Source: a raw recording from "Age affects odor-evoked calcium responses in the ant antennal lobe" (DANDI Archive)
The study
The authors use volumetric two-photon calcium imaging in living clonal raider ants (Ooceraea biroi) to ask whether odour coding in the antennal lobe differs between young, nurse-like ants (about two weeks old) and older, forager-like ants (about two months old). Ants receive five general odorants, two alarm pheromones or paraffin oil solvent; odours are at 3% or 48%.

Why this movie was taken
It is one of many trials in that collection, not chosen for what it shows, and may be uneventful. A 15-day-old worker (clonal line B; ie1-DsRed, ObirOrco-QF2, 15xQUAS-GCaMP6s) gets 3% ethylpyrazine, a general odorant, triggered from 2.4 to 7.4 s. GCaMP6s reports calcium in Orco-positive olfactory sensory axons in the glomeruli. Right antennal lobe; up is lateral, right anterior, though the picture may be rotated or mirrored. Top row: mean of 4 planes 25-70 µm deep; bottom: 4 planes 85-130 µm deep. Left: fluorescence, contrast set separately per row. Right: dF/F against the first 3 volumes (dark grey none, brighter a rise, black -25%). 40 volumes, 1.21 s apart, 0-47.18 s; 0.385 µm per pixel. Only 8 of 33 planes are used, so some glomeruli are missed. Planes are aligned in x and y only; depth shifts can cause flicker or mottling, and bleaching slow dimming.

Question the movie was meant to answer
Does calcium in the glomeruli change around the odour stimulus and, if so, where, when and for how long?

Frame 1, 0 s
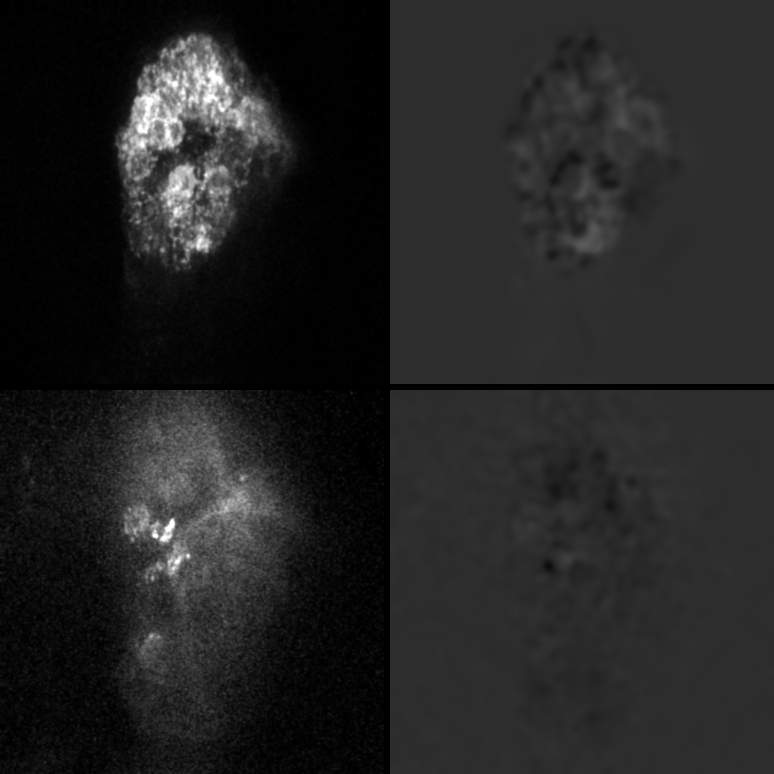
The right antennal lobe is at rest before the odour, its olfactory sensory axons holding baseline calcium. Each sensory neuron in the antenna typically expresses one odorant receptor together with Orco, the shared subunit that lets the receptor work as an odour-gated cation channel. Axons carrying the same receptor converge on a glomerulus, where they synapse onto projection neurons and local interneurons. Clonal raider ants have roughly 500 glomeruli. When spikes reach the terminals, voltage-gated channels admit calcium, which GCaMP6s reports. In mouse sensory neurons its signal decays with a time constant near 0.7 s after one spike (PMC5898788), and strong or sustained firing usually keeps it up for longer.

In the shallower planes, the axon terminals fill tightly packed, rounded glomeruli around a darker core, probably neurites of unlabelled interneurons and projection neurons. Deeper, only a few compact glomeruli stand out from haze, partly because scattering weakens the signal. Resting brightness reflects axon density and reporter level as well as calcium, so bright glomeruli are not necessarily active.

Weak, paired light and dark mottling follows glomerular edges, as a small depth shift would produce. A faint patch toward the presumed medial end could be spontaneous activity, but this volume is itself part of the baseline. The ethylpyrazine pulse at 2.4 s will test which receptor channels respond, and for how long.

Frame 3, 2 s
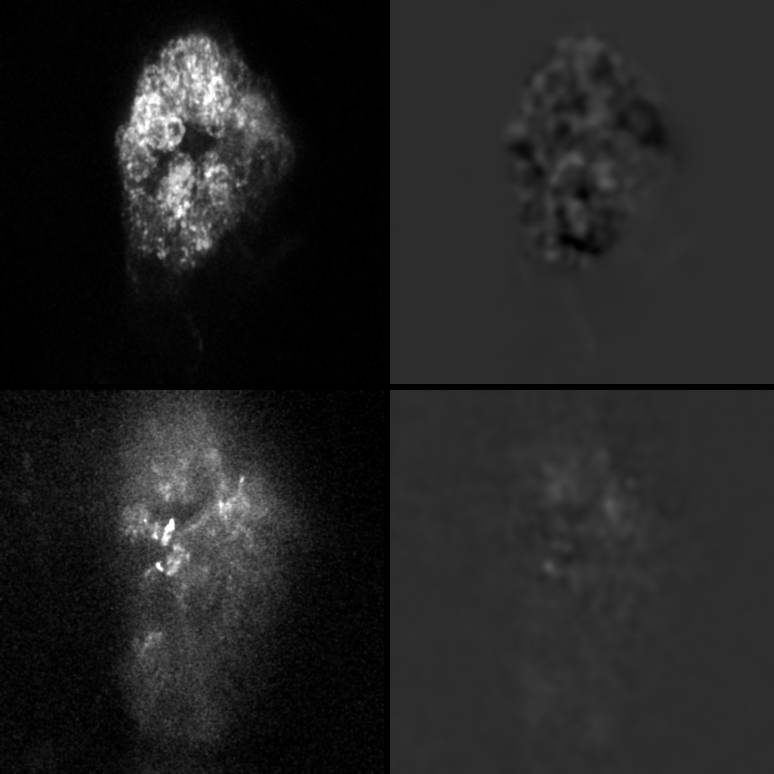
The antennal lobe appears to have moved in depth just as the odour is triggered, and no glomerulus shows a convincing calcium response yet. Deeper axon bundles and glomeruli sharpen out of the haze, a thin process comes into view beyond the presumed medial end of the shallower lobe, and light and dark patches appear together across many glomeruli. Receptor-driven calcium entry should instead fill particular glomeruli and leave their outlines unchanged. The brain probably shifted slightly inside the head, perhaps through muscle contraction or haemolymph pumping.

The medial patch, faintly raised at 0 s, is now among the darkest areas, so I would read it as displacement rather than the spontaneous activity I suggested. Because this volume is the third of the baseline, opposite deviations among the three are partly built in. Ethylpyrazine must still reach the antenna and open Orco-containing channels, so any response should appear in later volumes, and this shifted baseline could bias its apparent size.

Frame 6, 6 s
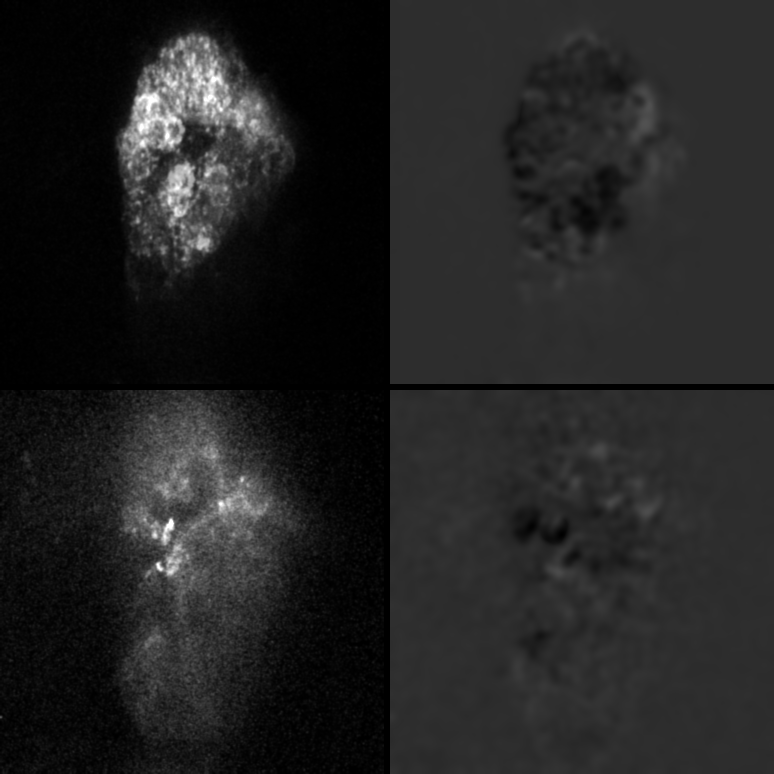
The antennal lobe moves again about 3 to 4 s into the odour pulse, and no glomerulus yet shows a clear response to ethylpyrazine. The mottled pattern from 2 s is largely held through 4 and 5 s, so the brain seems to have stayed displaced before shifting abruptly by 6 s. The presumed anterior flank then flips from among the darkest areas to slightly raised, the dark medial tip recovers, and the tissue between them darkens. In the same volume some glomeruli gain sharper rims and compact deep glomeruli lose signal, which fits a tilt or depth shift better than calcium entry.

The anterior rise is the best candidate for a response, but it follows the lobe's edge rather than filling one glomerulus. The decreases could include reduced sensory firing or presynaptic inhibition, though their patchiness gives little support. In this species, odours typically activate few glomeruli, so a weak response to 3% odour could be hidden or lie outside these planes.

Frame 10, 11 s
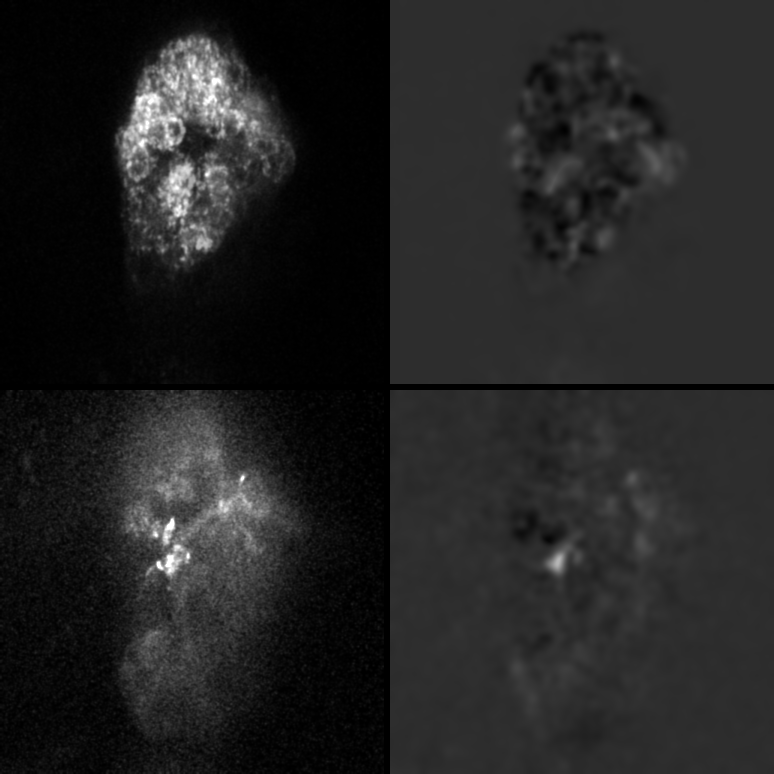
The shallow anterior tip of the lobe becomes the best candidate for an ethylpyrazine response as the odour pulse ends, although the lobe is still shifting. The presumed anterior flank goes dark at 7 s, brightens at 8 s and is below baseline again by 11 s, so that part has probably moved. Next to it, an oblique band of axon terminals at the tip stays roughly two thirds brighter than at rest through 8, 10 and 11 s, and deep anterior terminals are raised in the same volumes. Odour arriving late and lingering at the antenna could keep these axons firing past the command. When this ant received ethylpyrazine in another trial, the same band also brightened at about this time; ethanol gave no lasting rise. Movement still contributes, because the tip was near baseline at 7 s.

Deeper, a compact cluster of terminals brightens abruptly only at 11 s, 3.5 s after the command to stop the odour. Late or spontaneous firing is possible, but the neighbouring deep patch remains dark and a spot on the anterior axon bundle sharpens in the same volume, so depth movement is at least as likely.

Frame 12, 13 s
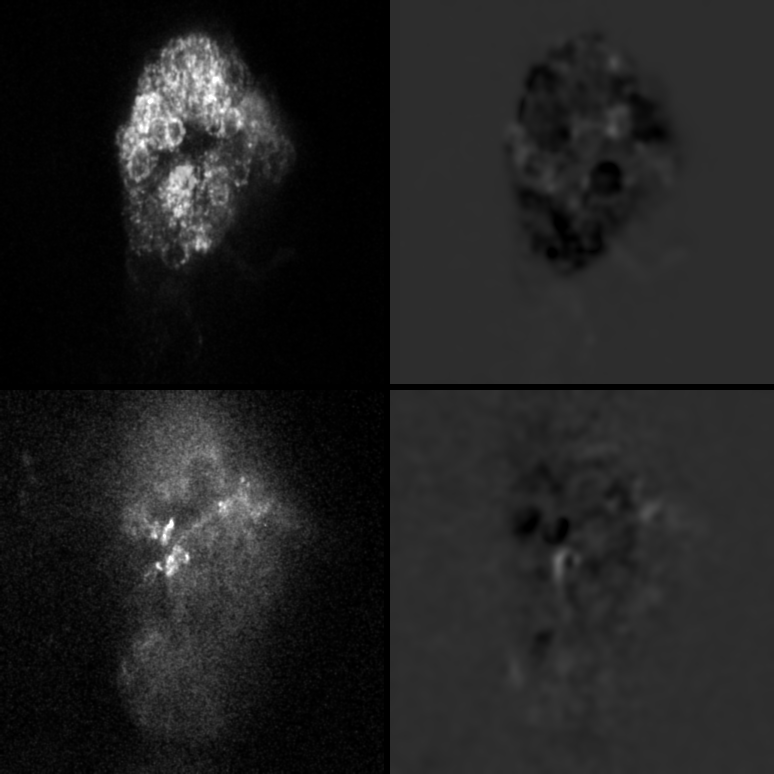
The lobe shifts depth again about 5 to 6 s after the odour command ends, and the raised anterior tip drops to near baseline as the flank beside it goes dark. The shallow tissue now looks much as it did at 7 s, when the tip was also dim, so the brain has probably returned near that depth and carried the band out of these planes. Calcium clearing from the terminals could add to the fall, but it would not darken the neighbouring flank below its starting level.

The deep candidate from 11 s shrinks at 12 s and is a thin crescent by 13 s, still nearly half as bright again as at rest, with two rounded patches of axon terminals dark beside it. Its change of outline favours movement, but a calcium contribution is not excluded.

Thin processes reappear beyond the presumed medial end by 12 s, and that end is dark at 13 s. One shallow, glomerulus-sized disc also darkens abruptly. In honeybees, sensory axons end in a glomerulus's outer cortex and leave the core free in most glomeruli (PMC3807565), so the plane may now cross such a core. Lost sensory firing is less likely, because this disc held no raised calcium from which to fall.

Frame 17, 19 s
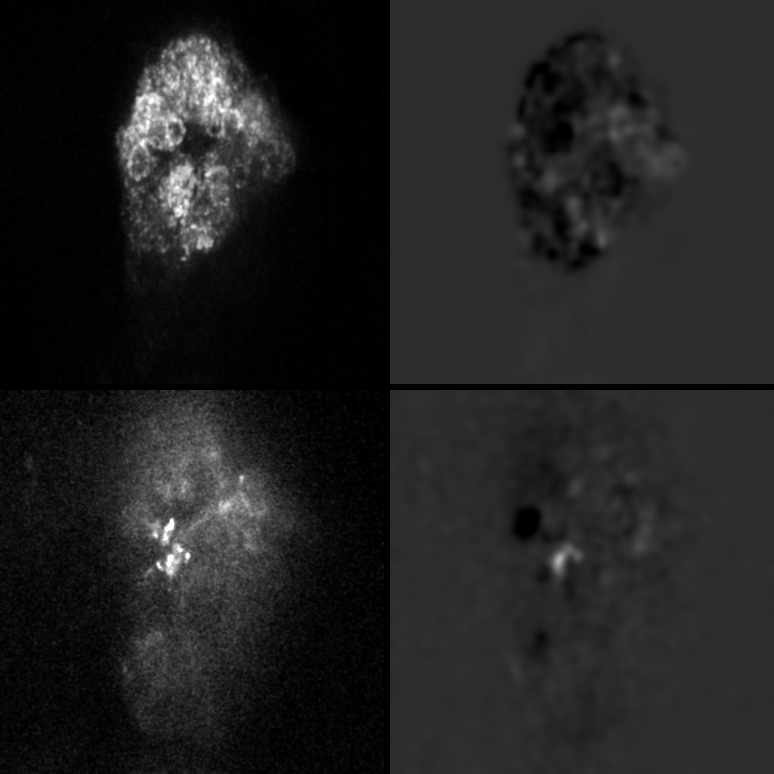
The anterior tip brightens again and remains raised through most of the period up to about 12 s after the odour command ends, so a lasting ethylpyrazine response there is still possible beneath the movement. The tip is up at 15 s, near baseline at 16 s when the flank goes dark and the tissue again resembles 13 s, and about 40% above rest at 17 to 19 s. Sensory firing that continues while odour lingers could produce this, but the single-volume gap shows how strongly depth alone can hide the band.

Deeper, the arc of axon terminals also stays bright, though unevenly: it strengthens at 16 s, weakens at 17 s and is strong again at 18 and 19 s. Sustained firing could keep calcium high there. However, a nearby rounded patch darkens over the same period and the compact clusters look sharper, so depth drift remains at least as likely. Presynaptic inhibition could lower calcium in the dark patch, but nothing here identifies it.

The dark glomerulus-sized disc deepens to 18 s and only partly recovers at 19 s, while glomeruli toward the posterior-lateral side slowly dim, as bleaching or a lasting offset would make them.

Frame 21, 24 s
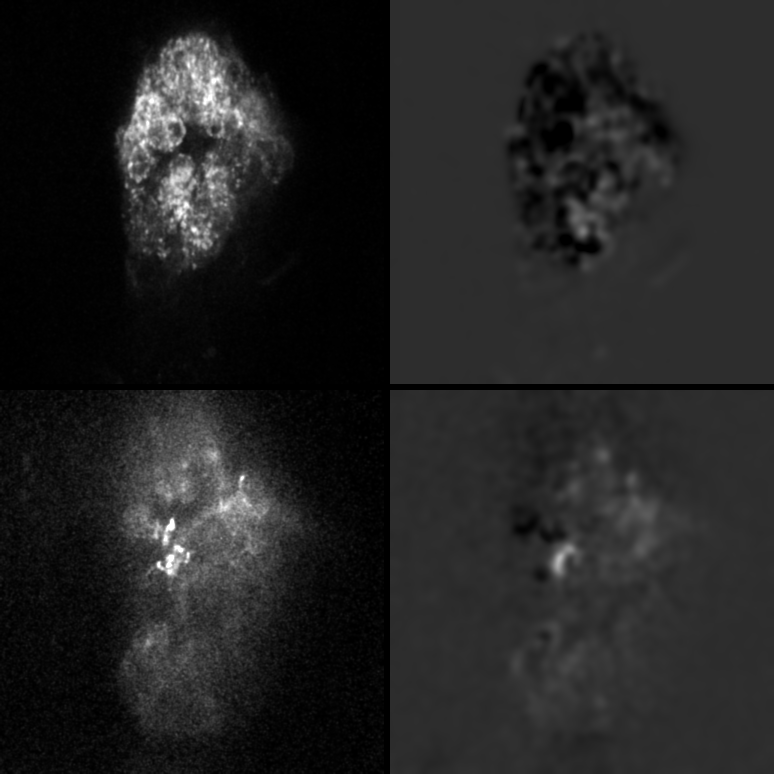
The antennal lobe is still moving 13 to 17 s after the odour command ends, while the anterior tip stays about a third to nearly a half brighter than at rest in every volume. The flank next to it swings above and below baseline meanwhile, so the tip's rise is steadier than its surroundings, as lingering calcium from sustained sensory firing would be. A lasting depth offset could still do the same, and this trial alone cannot tie it to ethylpyrazine.

Along the anterior-medial edge, shallow glomeruli brighten from 21 s. At 24 s the contrast jumps: a medial cluster of axon terminals brightens beside darkened neighbours, the anterior-lateral rim darkens and thin processes reappear beyond the medial end. This mixture suggests another shift, perhaps as muscle or haemolymph pumping moves the brain.

Deeper, the dark patch of terminals breaks up at 22 s and recovers only in part by 24 s. The arc beside it stays strong, so the two need not share one cause, and sustained firing remains possible there. The faint, broad rise across the deep anterior and medial tissue appears as glomerular outlines sharpen, favouring movement over late, widespread firing.

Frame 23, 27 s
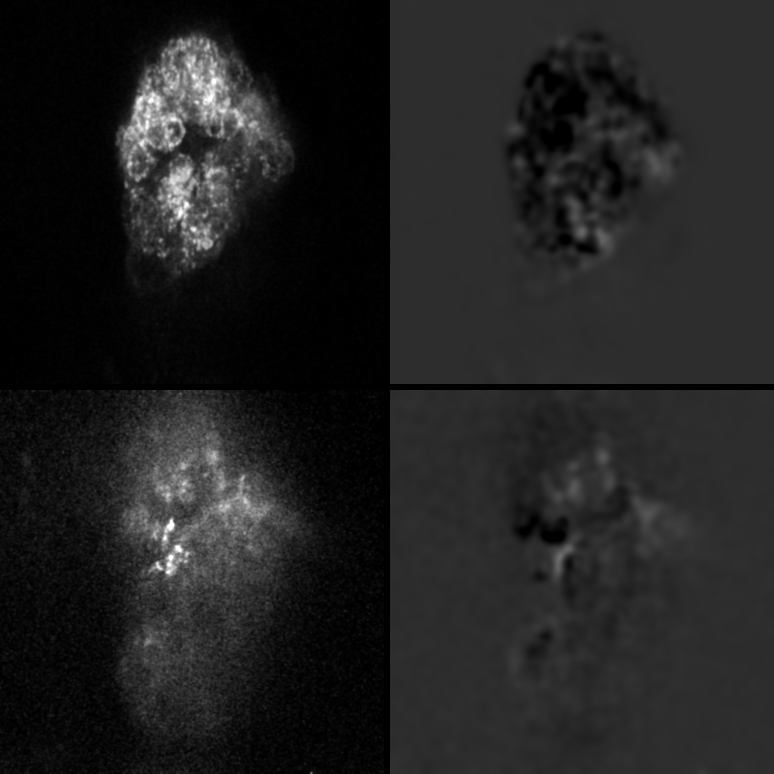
The antennal lobe is still shifting in depth about 18 to 19 s after the odour command ends, and its anterior tip remains raised, brightening further by 27 s. That persistence keeps a slow ethylpyrazine response possible at the tip, although this latest change coincides with another shift. At 25 s a broad group of shallow glomeruli toward the anterior-medial edge brightens, but by 27 s much of it is near or below baseline. GCaMP6s could lose a good part of a brief signal in one volume, but sinking below baseline and the opposite change at the tip point to tissue moving through the planes.

Deeper, the arc of axon terminals thins to a streak while the adjoining dark patch enlarges slightly. The arc has stayed bright for about 15 s and now weakens; calcium clearing and a displaced edge could both explain that. A small group of deep lateral glomeruli stays faintly raised through both volumes. Weak late firing is possible there, but their outlines also sharpen, and a dark border forms along the neighbouring axon bundle, so movement remains likelier.

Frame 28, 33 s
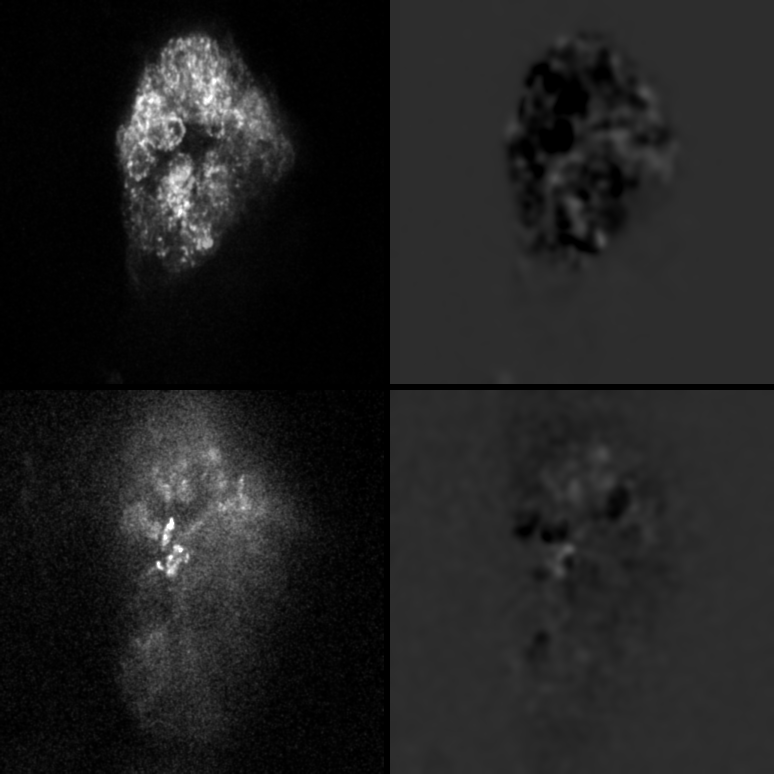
The antennal lobe keeps rocking in depth 20 to 25 s after the odour command ends, with the anterior tip still somewhat raised in every volume. It is weaker at 28 and 29 s and about 40% above rest at 30 and 31 s, so movement modulates any slow calcium signal there. A group of shallow glomeruli at the anterior-medial edge brightens at 28-29 s, fades at 30 s, brightens most at 31 s and is mostly gone by 33 s. Bursts of sensory firing could drive such rises, and one volume is long enough for much of a brief signal to clear. However, the nearby glomerulus-sized disc recovers at 31 s and darkens again at 33 s with them, so tissue moving through the planes is likelier.

Deeper, the streak of axon terminals broadens into an irregular cluster at 28 s and then keeps losing its rise. The deep lateral glomeruli remain faintly raised, so weak sustained firing there is not excluded, though a neighbouring rounded area darkens at 33 s.

The lasting darkening lies among shallow glomeruli toward the posterior-lateral side, now about a third below their starting level. A lasting depth offset with some bleaching suits that better than inhibition.

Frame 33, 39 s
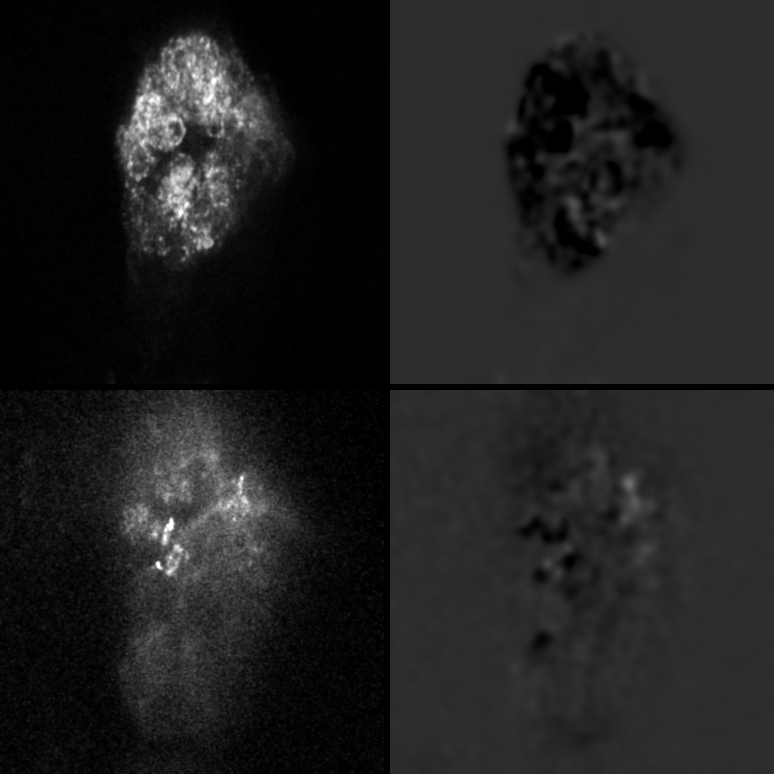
The antennal lobe begins to rock back and forth on every volume, 26 to 31 s after the odour command ends, and the earlier rise at the anterior tip now returns only in some of them. The deep anterior axon bundle brightens at 34, 36 and 39 s and weakens at 35 and 38 s. The shallow tip does the reverse, most clearly at 38 s, when it is about 40% above rest, and at 39 s, when it is below. Such opposite changes at two depths suit tissue moving through the planes far better than spikes in both sets of axons. Any remaining slow calcium signal at the tip is fading or hidden by this rocking.

The anterior-medial glomeruli are brighter from 34 to 36 s and dark at 38 s, when a faint structure beyond the medial end also strengthens. Reciprocal inhibition between glomeruli could not easily explain that outside structure.

Deeper, the faint lateral rise largely fades by 35 s, weakening the sustained firing I left open at 33 s, and the dark rounded area beside it recovers by 34 s. The central cluster's rise also ends. At 39 s the anterior bundle sharpens as it brightens, favouring displacement over spontaneous spikes.

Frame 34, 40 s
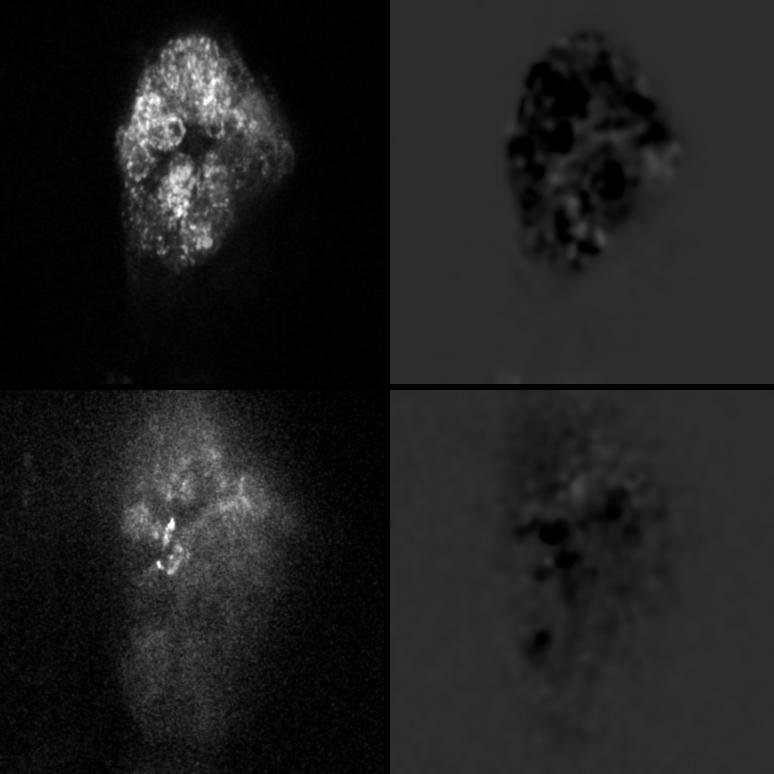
The antennal lobe rocks back within one volume, about 33 s after the odour command ends, and the anterior rise at 39 s now looks like displacement rather than spontaneous spikes. The deep anterior axon bundle and its terminals go from brighter than baseline to partly below it at 40 s, and the bundle's crisp branches blur. GCaMP6s could lose much of a brief signal in 1.2 s, but calcium clearance would not carry it below its resting level. In the same volume the shallow anterior tip brightens by about a quarter over rest and the faint structure beyond the medial end returns, the pairing seen at 38 s, so the brain has probably revisited that depth or tilt. The tip is less bright than at 38 s, as a slowly fading calcium signal or bleaching would leave it.

The deep central cluster drops further below its starting level, leaving mostly dark patches, so sustained firing there has little support left. A glomerulus-sized shallow area also darkens; inhibition could lower terminal calcium, but movement explains it more simply. A small new deep lateral rise is no larger than the earlier fluctuations.

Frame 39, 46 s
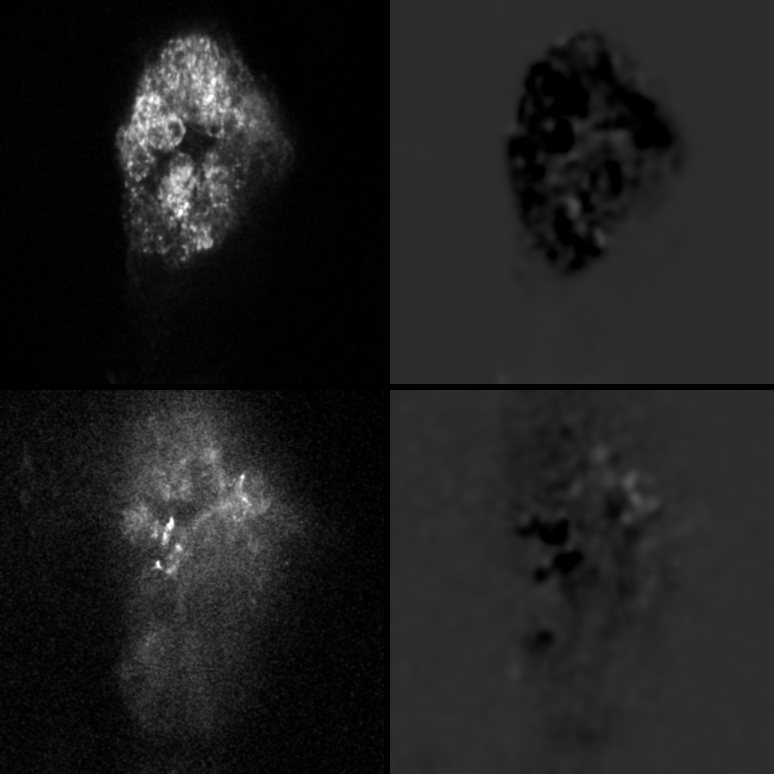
The antennal lobe keeps rocking back and forth on every volume, 33 to 39 s after the odour command ends, and its sensory axons show no new late rise that could be tied to ethylpyrazine. The deep anterior axon bundle and terminals brighten at 41, 44 and 46 s and fall back at 42 and 45 s, while the shallow anterior tip does the reverse almost exactly. The tip's brighter turns shrink, to about a third above rest at 42 s and a tenth at 45 s, so the rise that followed the odour is nearly gone or has bleached away. The bundle's branches look crisp at 46 s, so tissue is probably entering and leaving these planes. Bursts of spikes would not easily make the two depths change in opposition.

Such regular alternation, begun at 34 s, suggests rhythmic haemolymph pumping or muscle contraction. It appears as a 2.4 s cycle, but one volume per 1.21 s could alias a faster rhythm. The faint structure beyond the medial end usually returns with the bright tip, yet it is also weakly visible at 44 s, so a two-position picture is too simple. Persistent dark patches at both depths barely change, fitting a lasting offset plus some bleaching better than sustained inhibition.

